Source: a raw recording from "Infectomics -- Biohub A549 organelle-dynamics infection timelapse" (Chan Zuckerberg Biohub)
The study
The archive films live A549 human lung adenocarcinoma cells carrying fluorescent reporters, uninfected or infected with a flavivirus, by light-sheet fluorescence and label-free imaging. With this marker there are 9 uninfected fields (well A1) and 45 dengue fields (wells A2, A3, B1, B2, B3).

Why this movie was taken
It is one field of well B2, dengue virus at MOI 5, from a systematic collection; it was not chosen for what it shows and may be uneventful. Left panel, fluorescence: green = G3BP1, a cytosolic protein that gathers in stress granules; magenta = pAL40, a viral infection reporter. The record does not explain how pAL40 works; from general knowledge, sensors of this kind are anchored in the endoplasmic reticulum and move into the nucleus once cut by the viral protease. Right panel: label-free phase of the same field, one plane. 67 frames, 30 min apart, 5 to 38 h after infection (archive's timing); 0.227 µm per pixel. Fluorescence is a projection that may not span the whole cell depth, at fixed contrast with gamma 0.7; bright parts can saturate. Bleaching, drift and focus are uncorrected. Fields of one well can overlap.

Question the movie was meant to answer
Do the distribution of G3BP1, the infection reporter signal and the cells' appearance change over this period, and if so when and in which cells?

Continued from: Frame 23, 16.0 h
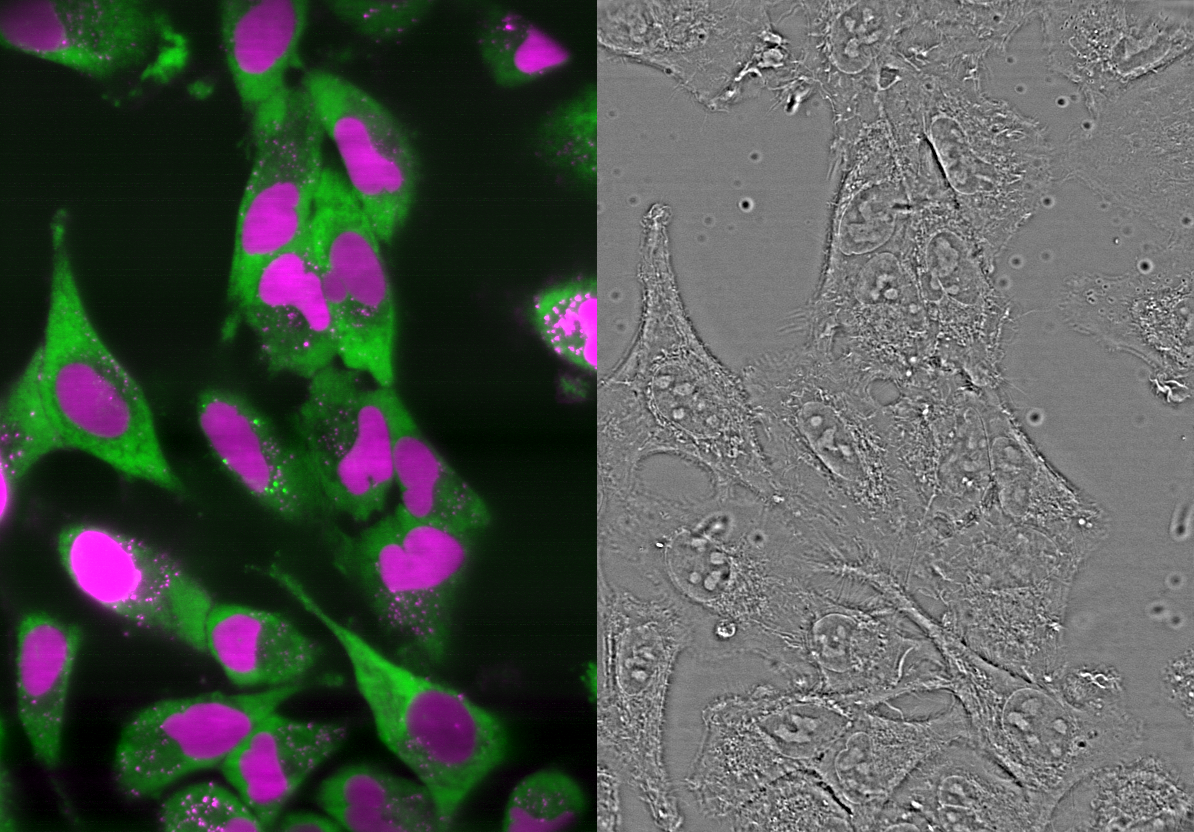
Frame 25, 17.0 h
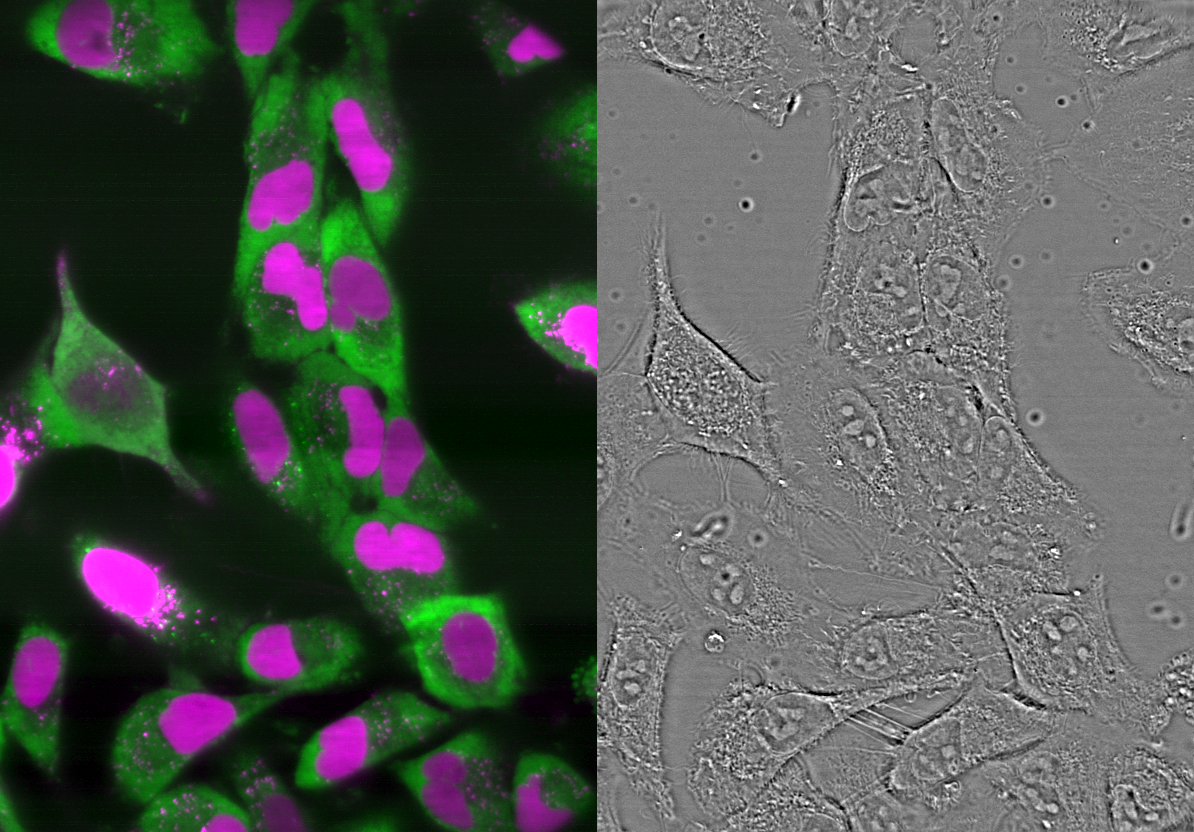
The large angular cell left of the upper group probably enters mitosis between 16.5 and 17.0 h. Its diffuse nuclear pAL40 spreads through the cell, even into its processes, while G3BP1 enters the nuclear area and the nucleoli disappear. This shows that the nuclear pool is largely soluble and supports envelope breakdown. The body contracts but has not rounded, so early mitosis is likelier than death, though not proven.

In the flat granule-bearing cell, G3BP1 foci weaken by 16.5 h, yet small foci remain at 17.0 h. They may be partly dissolving and re-forming as translation recovers and stalls, although focus changes could contribute. A tiny G3BP1 focus now sits beside the saturated nucleus of the first high-reporter cell at both 16.5 and 17.0 h, so granule formation there can no longer be excluded. That cell has moved away from the left edge, where a second high-reporter cell, also with a saturated nucleus and crowded pAL40 vesicles, has moved in next to the angular cell.

The central cell reverses direction, withdraws its tail and settles against the group, its nucleus brighter than before but still below its neighbours', indicating active motility. Other nuclei keep their reporter signal.

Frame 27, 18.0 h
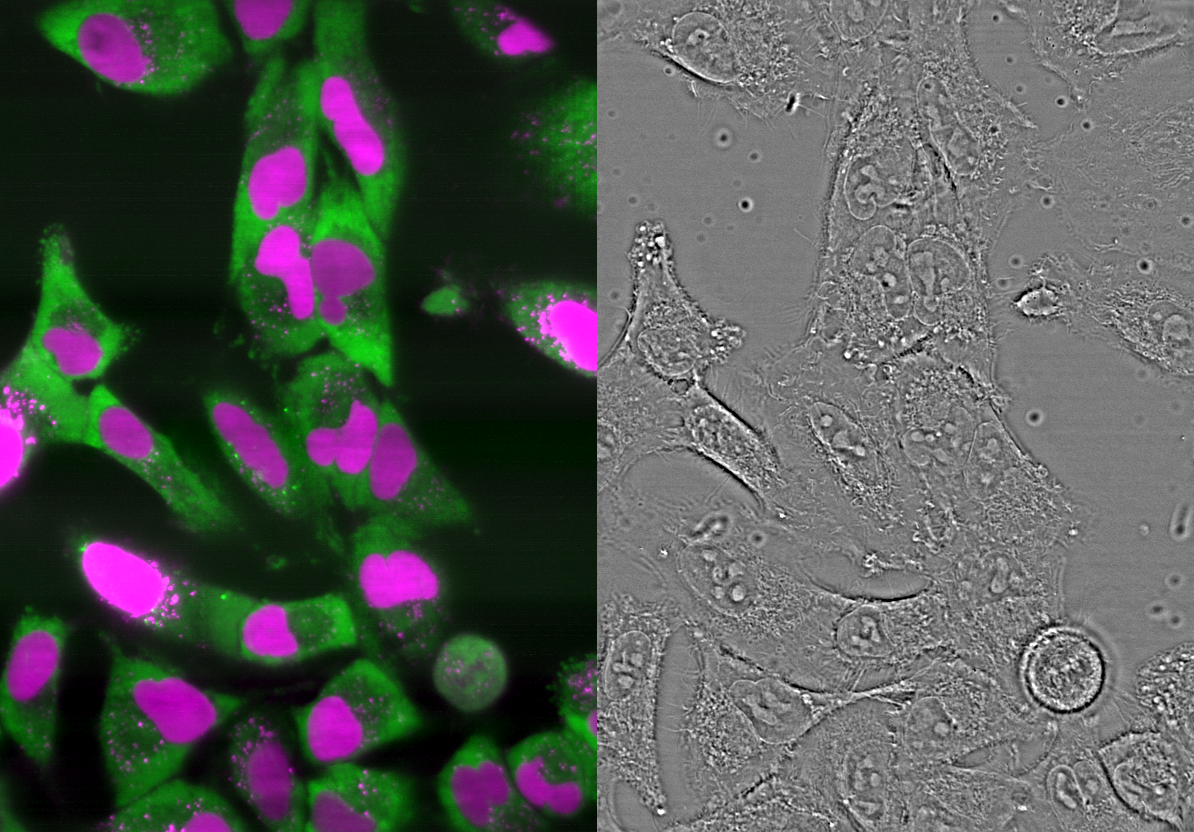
The angular cell completes division, confirming that the earlier dispersal of pAL40 was mitotic entry rather than death. By 17.5 h it has become two small, round daughters, one blebbing, each still tethered by a retraction process. By 18.0 h both are spreading along those processes, and their nuclei exclude G3BP1 and have regained pAL40. Nuclear reporter therefore recovers within about half an hour, as active import of an already soluble pool would predict. The once-central motile cell, flat with a dim intact nucleus at 17.5 h, is spherical at 18.0 h, its G3BP1 mixed throughout except for a darker central band, probably aligned chromosomes.

In the flat granule-bearing cell, G3BP1 foci become more numerous by 17.5 h and persist beside the nucleus, so the response is sustained but fluctuating. Several small foci also lie in the thin cytoplasm near the saturated nucleus below it, with fewer at 18.0 h; this strengthens the case for granules there, though the border with its neighbour is unclear. Most other cells keep smooth G3BP1.

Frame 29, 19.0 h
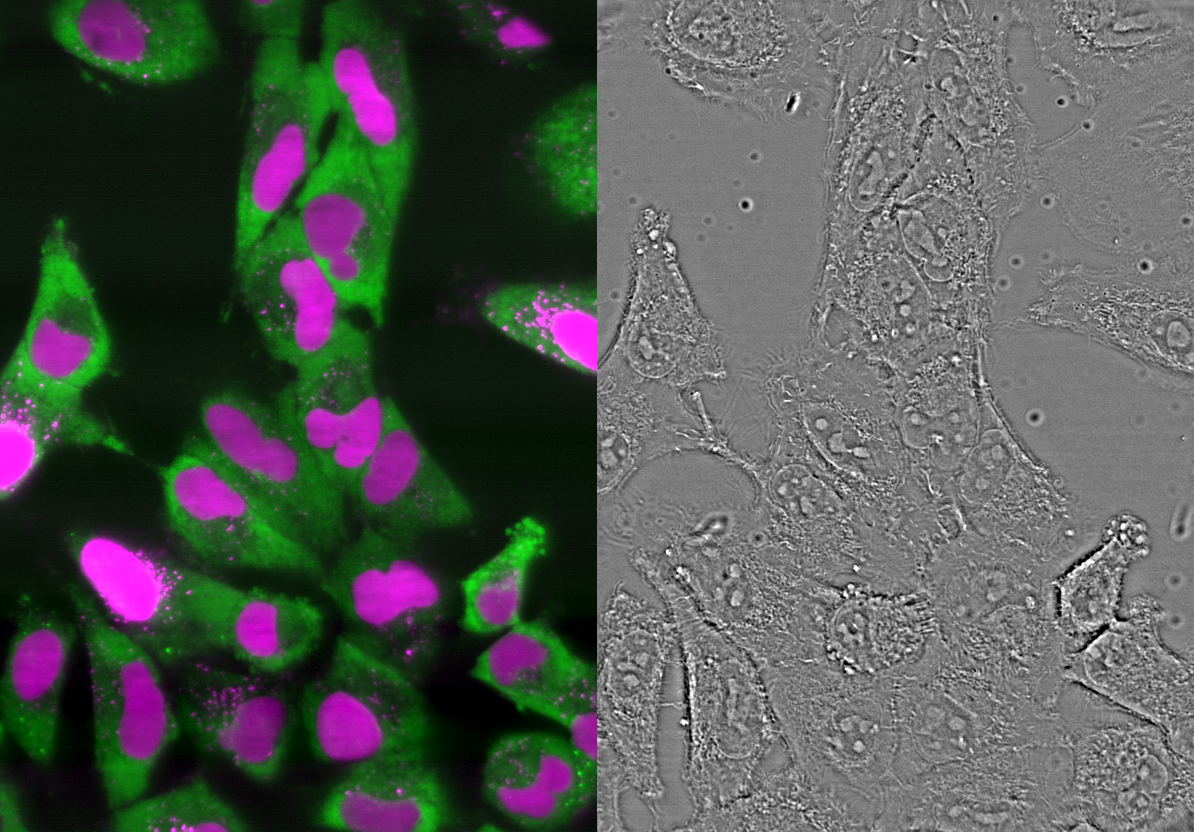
The once-central motile cell completes division, confirming that its rounding was mitotic. By 18.5 h it has become two rounded daughters, and by 19.0 h both are spreading with intact nuclei, one along a G3BP1-rich process with a blebbed tip. Their nuclei have already regained pAL40, probably by re-importing reporter that was free before division. The lower daughter of the angular cell crawls away from its sister, drawing out a thin tether, and settles against the flat granule-bearing cell.

That flat cell loses nearly all its G3BP1 foci by 19.0 h. The foci near the saturated nucleus below it also dwindle, though a faint one remains. The granules are therefore probably dissolving, as would happen if translation recovered or virus suppressed assembly; a focus change could hide some.

The neighbour to the right of that saturated nucleus pulls in its edge, leaving a scalloped margin, but its nucleus stays intact, so retraction or early rounding is possible. Nuclear pAL40 has stopped rising across most of the field, so the bulk of cleavage and import may have levelled off.

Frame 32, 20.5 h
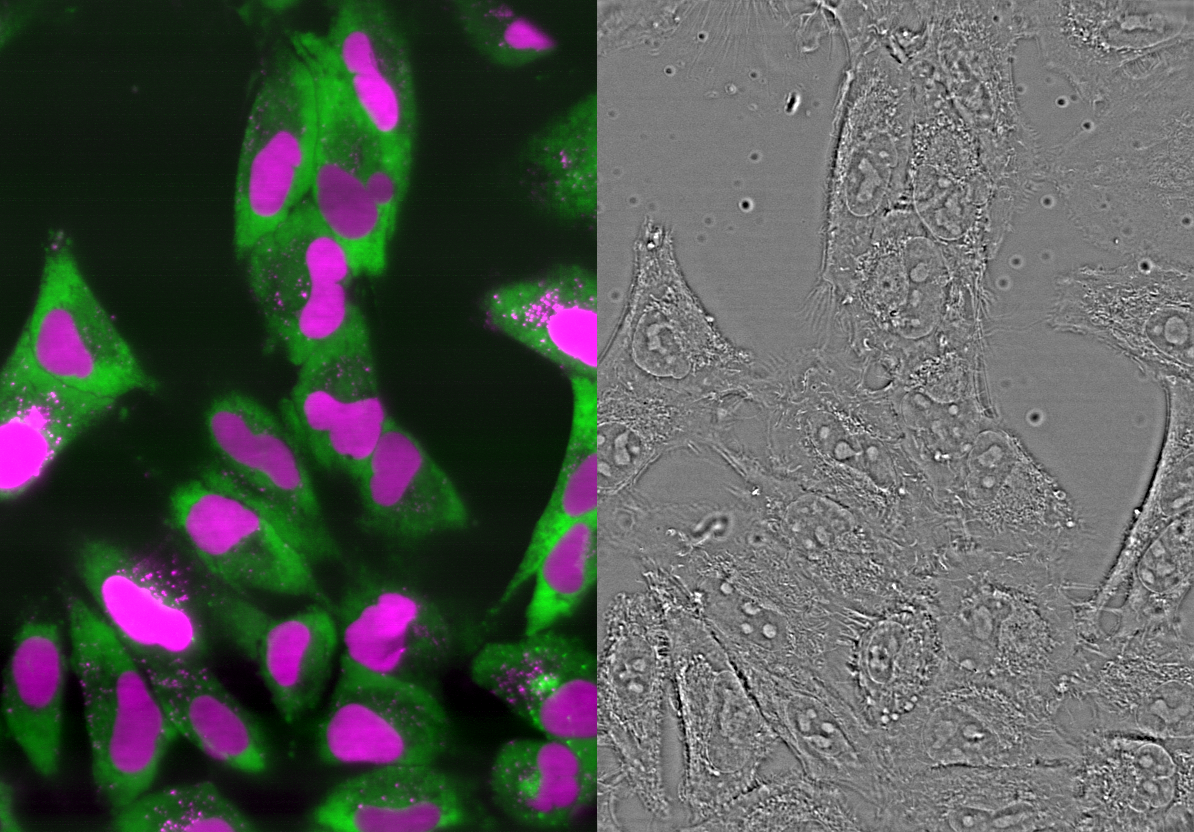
Stress granules now appear in a different cell. At the lower right edge, a cell with crowded pAL40 vesicles shows sharp G3BP1 foci by 19.5 h, which persist and cluster beside its nucleus through 20.5 h. Stalled translation initiation, perhaps after viral RNA sensing, would explain them. Neighbours covered this cell and it lay partly outside the field, so its granules may have formed earlier. The original flat granule-bearing cell stays almost smooth, supporting dissolution. Nuclear pAL40 in the newly granular cell is only moderate, so granules and reporter level again do not match.

Cycling has not ended: at the upper border a flat cell pulls in between 19.5 and 20.0 h, leaving many retraction fibres as its G3BP1 evens out, which suggests mitotic entry although most of the cell is out of view. The motile cell's two daughters lose their blebs, elongate and crawl along the right edge, showing rapid post-mitotic recovery. The angular cell's daughters lose their tether.

The scalloped cell beside the saturated nucleus keeps contracting but retains an intact nucleus, favouring retraction over mitosis so far. The lobed nucleus to its right brightens and wrinkles; reporter import is possible, but compaction would also concentrate pAL40.

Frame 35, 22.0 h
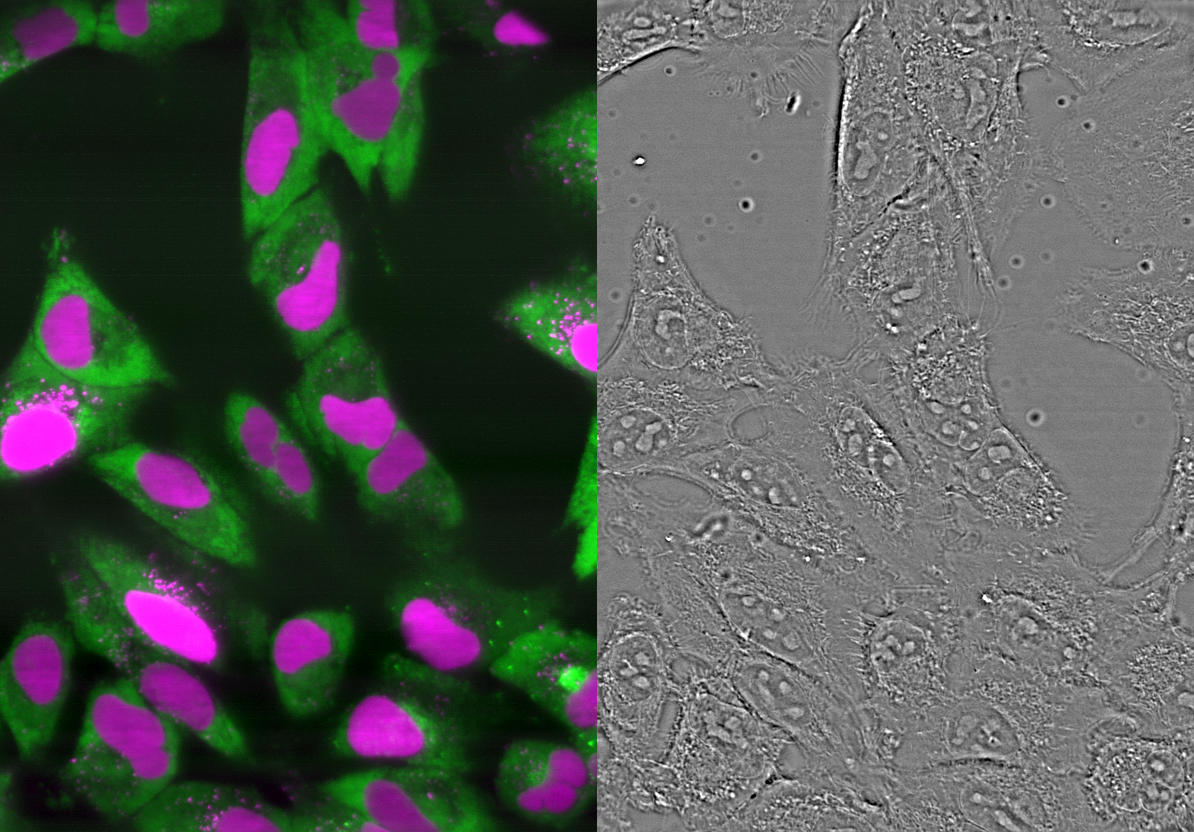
The stress-granule response strengthens in the lower-right cell and may be spreading to its neighbour. Beside the first cell's nucleus, the G3BP1 cluster enlarges into a bright mass by 21.5 h, while separate foci persist. This suggests that granules are merging or collecting there as translation stays blocked. By 22.0 h, scattered G3BP1 foci also dot the thin cytoplasm between this cell and its left neighbour, whose nucleus was wrinkled. They probably belong to that neighbour, though overlapping cell edges leave ownership uncertain. Its nucleus smooths out while staying bright, so physical folding contributed to its earlier appearance, and death is less likely. A large cell near the lower border also gathers G3BP1 along one side of its nucleus by 22.0 h.

At the upper border, blebbing cytoplasm re-spreads at 21.0 h where the contracted cell had been, and two nuclei lie there by 21.5 h, probably its daughters.

The scalloped cell re-spreads with its nucleus intact, confirming reversible retraction rather than mitosis. Nearby, the cell with a waisted nucleus develops two distinct lobes without rounding or mixing its compartments, favouring nuclear deformation or overlapping nuclei over mitosis. The upper pair pulls away from the cell below, drawing out a tail, so motility persists. Nuclear pAL40 shows no clear field-wide rise.

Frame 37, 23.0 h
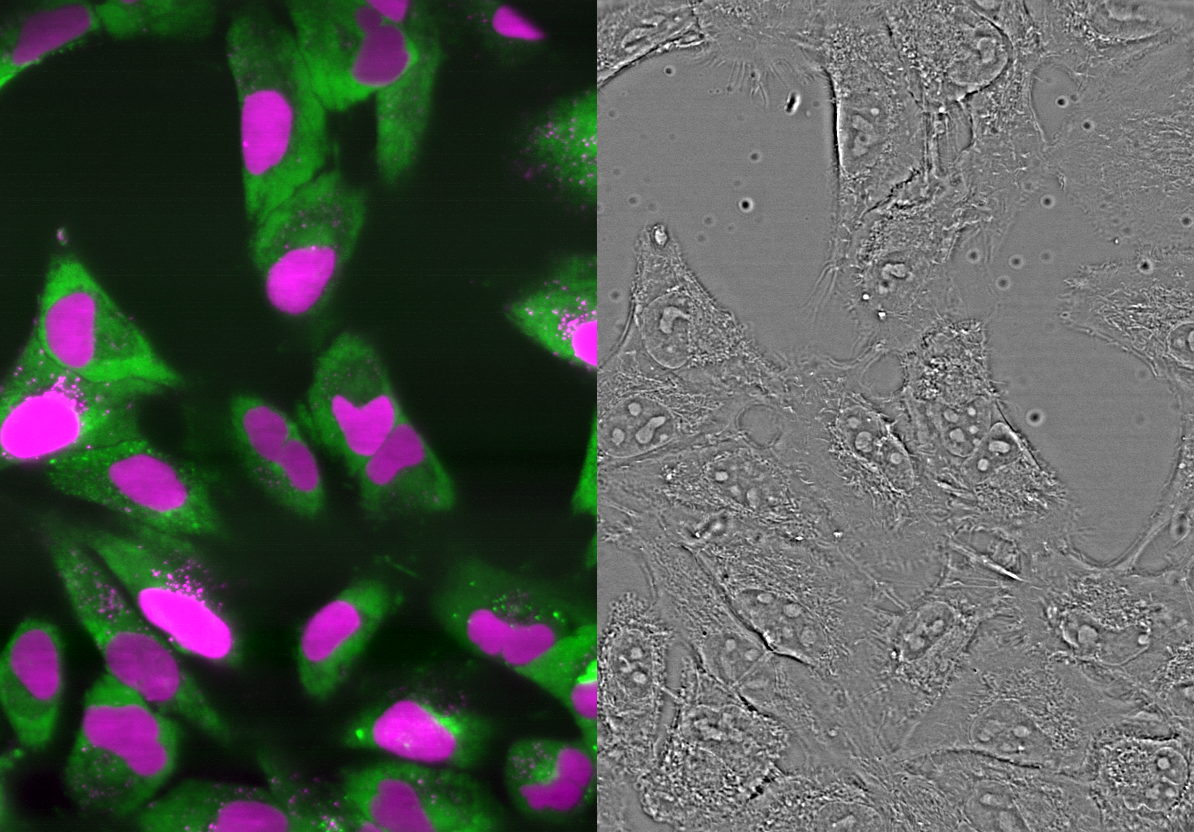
The stress-granule response now reaches another cell near the lower border. Its G3BP1, already brighter along one side of the nucleus at 22.0 h, becomes clumped there, and by 23.0 h it also forms a sharp focus on the opposite side. Blocked translation initiation would explain this, perhaps after viral RNA sensing, though a shared local stress is also possible. Fine G3BP1 specks also appear in the spindle-shaped cell between the two saturated-nucleus cells, probably early granules, but they need to persist.

The foci beside the first granular cell move with the left neighbour as its nucleus bends and shifts, strengthening their assignment to that neighbour. The earlier bright mass now lies mostly outside the field, so its fate is unknown.

Nuclear pAL40 changes little while granules spread, again separating the two readouts. The upper chain detaches from the pair below and its lowest nucleus rounds out, suggesting that migration had stretched it. No new mitosis is evident.

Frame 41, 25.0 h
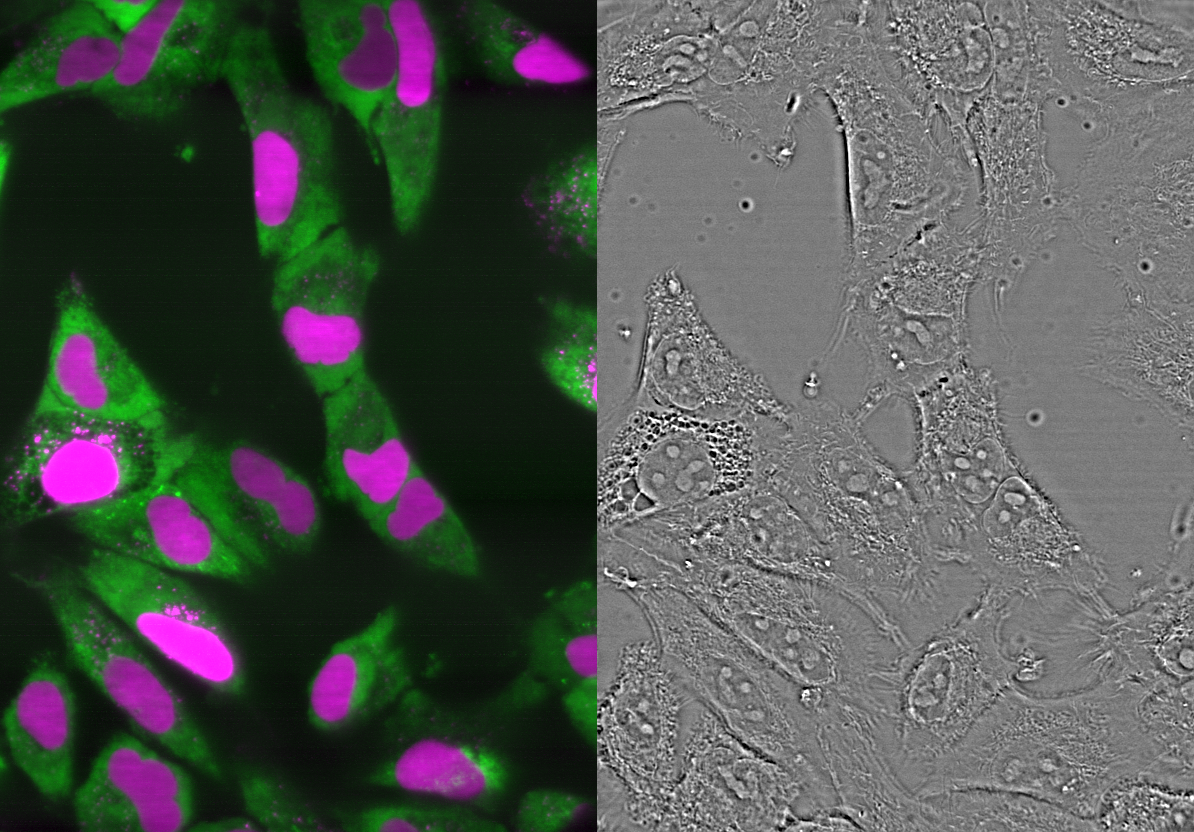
The high-reporter cell now at the left edge, which entered the field at about 16 h, undergoes massive cytoplasmic vacuolation. Phase-visible vacuoles appear beside its nucleus by 24.0 h and pack the cytoplasm by 25.0 h. They exclude G3BP1, leaving dark holes, while pAL40 vesicles spread among them. The nucleus rounds but keeps its boundary and nucleoli, so death is not established. Swollen ER or endolysosomes could explain this; related flaviviruses can cause ER-derived vacuoles, but these are unidentified here. The other saturated-nucleus cell, below it, is the first one to have activated its reporter, yet it does not vacuolate, so neither reporter level nor time since activation alone predicts this change.

Between those two cells, the spindle-shaped cell's G3BP1 specks sharpen into foci by 23.5 h and persist, shifting around the nucleus, which supports real stress granules. The lower-border cell loses its sharpest focus by 24.0 h, though uneven clumps remain, suggesting partial dissolution or movement out of focus.

The upper chain regains contact with the pair below by 24.5 h. Elsewhere, nuclear pAL40 changes little, and no mitosis is evident.

